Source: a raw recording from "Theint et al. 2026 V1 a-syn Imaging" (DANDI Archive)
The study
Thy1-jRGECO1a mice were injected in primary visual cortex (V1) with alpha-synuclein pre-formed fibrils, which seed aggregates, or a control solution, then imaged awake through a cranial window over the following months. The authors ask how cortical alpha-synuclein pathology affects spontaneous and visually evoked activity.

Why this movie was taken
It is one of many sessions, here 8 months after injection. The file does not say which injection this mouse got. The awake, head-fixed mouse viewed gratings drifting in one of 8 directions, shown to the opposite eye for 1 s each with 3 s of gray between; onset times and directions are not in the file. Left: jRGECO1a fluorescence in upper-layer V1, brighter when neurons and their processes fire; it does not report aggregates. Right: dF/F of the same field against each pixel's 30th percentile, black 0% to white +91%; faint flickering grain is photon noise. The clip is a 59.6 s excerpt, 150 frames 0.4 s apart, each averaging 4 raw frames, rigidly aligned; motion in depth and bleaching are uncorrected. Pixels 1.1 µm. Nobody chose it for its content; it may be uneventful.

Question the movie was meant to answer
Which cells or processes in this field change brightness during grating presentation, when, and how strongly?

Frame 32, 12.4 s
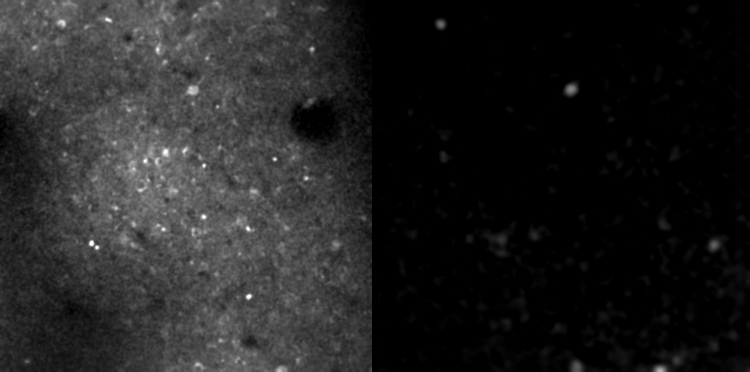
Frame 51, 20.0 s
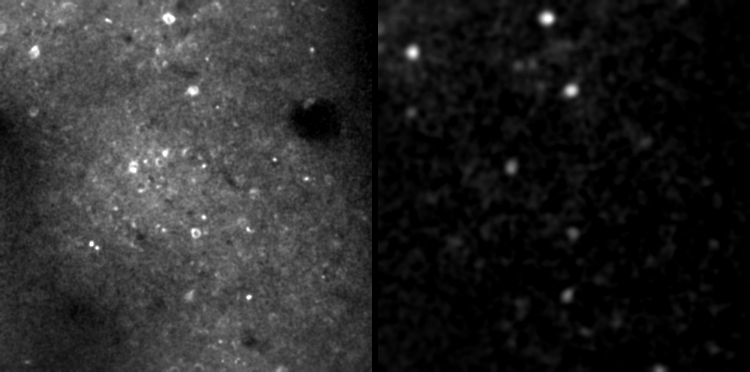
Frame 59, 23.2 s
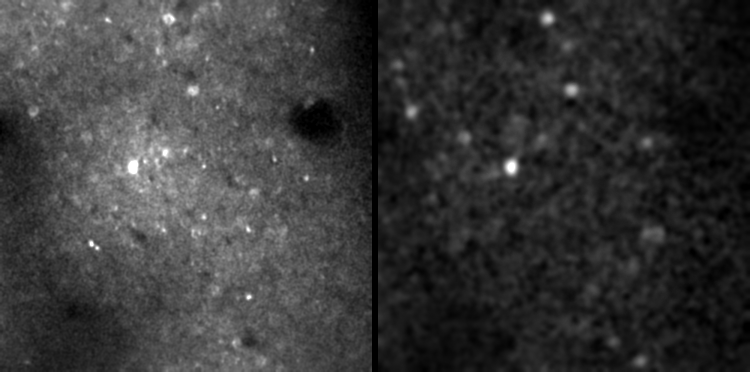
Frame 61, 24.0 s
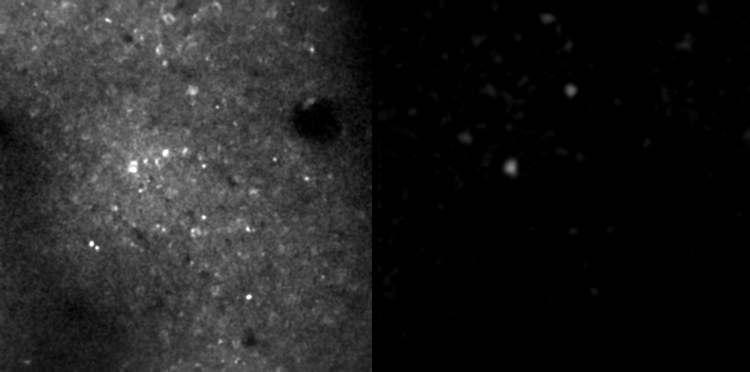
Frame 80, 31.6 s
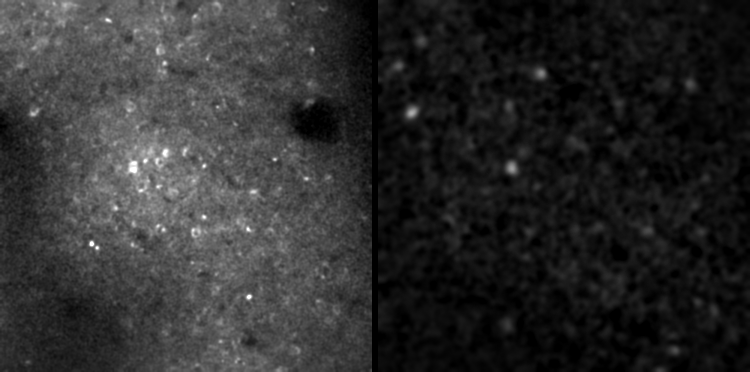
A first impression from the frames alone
A field-spanning group of about eight neurons, larger than the notes describe, comes on in two epochs and is mostly silent between. Seen: besides the three cells in the notes, two somata near the right side (one at 13.6, 18.4, 45.6, 50.8 s; one at 12.4, 13.6, 22.0, 46.8, 49.2 s), a lower-field soma (20.0-20.4, 45.6-46.8, 50.8-52.4 s) and two lower-edge somata (12.4, 18.4-22.0, 46.8-52.4 s) appear mainly in the same two epochs. In the sampled frames between them (25-43 s) they are largely dark, while other cells, such as an upper-left soma at 30.4, 37.2-37.6 and 40.8 s, take over. Both epochs begin with the neuropil low, so this is a switch of membership, not a general gain increase. Inference: a recurring ensemble set by shared tuning, running/arousal or recurrent coupling. The members are scattered across the field, so local spread or one moving patch of tissue does not explain it.

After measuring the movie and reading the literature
Scattered neuron group returns with the stimulus cycle
In one awake mouse watching moving stripes, seven scattered visual-cortex neurons were active in the same two periods of about 12 seconds, 32 seconds apart, which is the time needed to show all eight stripe directions once, so the repeat probably comes from the stimulus cycle; this is inferred, because stimulus times and the animal's behaviour were not available.

What is missing comes first: no stimulus times, directions, running or pupil are available, and the clip holds under two stimulus cycles. The cause below is inferred.

The first reader's observation stands for seven of eight named cells. After ring-neuropil subtraction they are active at about 12-24 s and 44-56 s and near baseline between; one lower-edge cell hardly repeats. The group is not a product of picking: the six ROIs most active in the first epoch, chosen from the first 28 s alone, correlate at 0.65 in the remaining time, against 0.02 for random sets. Another set of ROIs is reliably lower in both epochs.

Processing could not easily have produced this. Alignment shifts, image structure and constant puncta do not differ between states, and I used fluorescence, not the percentile-based dF/F panel. Averaging four raw frames hides sub-0.4 s timing. The excerpt limits us to two occurrences, so it cannot establish a period alone. Single-plane imaging leaves small depth motion possible but unlikely.

The reader did not note the spacing. The epochs recur 32 s apart, and eight directions at four seconds each take 32 s. A population repeat at exactly 32.0 s appears in three of five grating movies (this one, the same mouse at one month, mouse 328), with block-shuffle p of 0.003 or less, but not in either movie of mouse 123 or in the black-screen movie. About a quarter to a third of ROIs carry it. The simplest account is a fixed direction order and shared direction preference. The reader's "shared tuning" is thus favoured over a stimulus-independent ensemble.

Several results go against simple tuning. One cell stays elevated across about three trials and their gray gaps; the others burst irregularly, with correlations of 0.11 and 0.26 inside epochs. Regressing out the epochs removes the trial-binned repeat in this movie (p = 0.32). No repeat appears at 16 s. Long on/off states also occur in the black-screen movie, 27 of 142 ROIs. Behaviour, accidental or evoked by certain directions, therefore remains a serious rival; locomotion alters excitatory activity during gratings.

Oppositely changing ensembles in V1 during gratings are already described (PMC11015011). What is left is one clip's 12 s duration and 32 s return. The practical value is a caution: with an apparently cyclic stimulus, a 32 s recurrence should not be read as intrinsic dynamics. Nothing here bears on alpha-synuclein. Decisive test: further epochs at 32 s steps in the full 150 s recording, with running and pupil.

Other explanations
1. Running or arousal bouts spaced 32 s by accident (about 20%). For: plateaus that ignore gray, loose timing, opposing sets, long on/off states in the black-screen movie. Against: spacing equals the cycle within a frame; weakly modulated ROIs repeat at 32.0 s too; same lag in another session and mouse. It could explain the epochs even if the 32 s repeat of other ROIs is visual. Not excluded.

2. Behaviour or eye movement evoked by certain directions (about 15%). Predicts the 32 s lag and fits the plateau better than tuning. Untestable here.

3. Recurrent ensemble independent of the stimulus (about 8%). For: two occurrences cannot fix a period. Against: the exact cycle lag, absent in the black-screen movie.

4. Focus, motion or neuropil artefact (about 2%). Against: checks.

5. Alpha-synuclein pathology: not testable.

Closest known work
Nearest, PMC11015011 (passages opened): awake mouse V1, 8-direction gratings; ensembles tuned to the stimulus consist of activated cells plus selectively inactivated cells. Same: scattered coactive group with an opposite-going group. Differs: random order, known stimulus times, locomotion measured. Left as new here: only the 12 s span and the 32 s return, in one clip.

PMC8376248 (passages opened): recurring L2/3 V1 ensembles, evoked and spontaneous, lasting weeks. Differs: one direction per mouse at random intervals.

PMC5030095 (passages opened): during gratings 47% of V1 excitatory cells were locomotion-responsive; directions randomised. Supports the behaviour rival.

PMC8643497 (passages opened): fibril seeding raises pairwise correlation during whisking in S1; no gratings.

PMC4974656, PMC5078743 (abstracts only): orientation preferences largely intermixed with weak clustering.

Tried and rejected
- Focus or xy motion: rejected. Neuropil bleed-through: rejected. Whole-field gain: rejected, other ROIs fall.
- Tight fine-timescale ensemble: not supported.
- Trial-binned lag-8 test: main p = 0.003, lost after epoch regression (p = 0.32); mouse 285 at 1 month 0 of 3,000; mouse 328 p = 0.16 (failed, before high-pass); mouse 123 and spontaneous negative.
- 11.2 s window compared with itself 32 s later, mean r: main 0.72, 1 month 0.27, mouse 328 0.10, mouse 123 0.03 and 0.06, spontaneous -0.17. Mouse 328 is weak by this measure.
- Positive control: mixing 30% of the first 28 s into the second cycle is recovered at 32.0 s in all three negative movies, but it copies noise too, so it shows the method works rather than how weak a repeat it would detect.
- ROI bootstraps (99.8%, 92%, 100%) ignore shared time structure; block shuffles replace them.
- Grating onset phase from a 4 s fold: too variable to say whether epochs begin before or at a grating.
- My earlier statement that no other movie has long on/off states was by eye and is withdrawn.
- Literature searches found nothing closer.

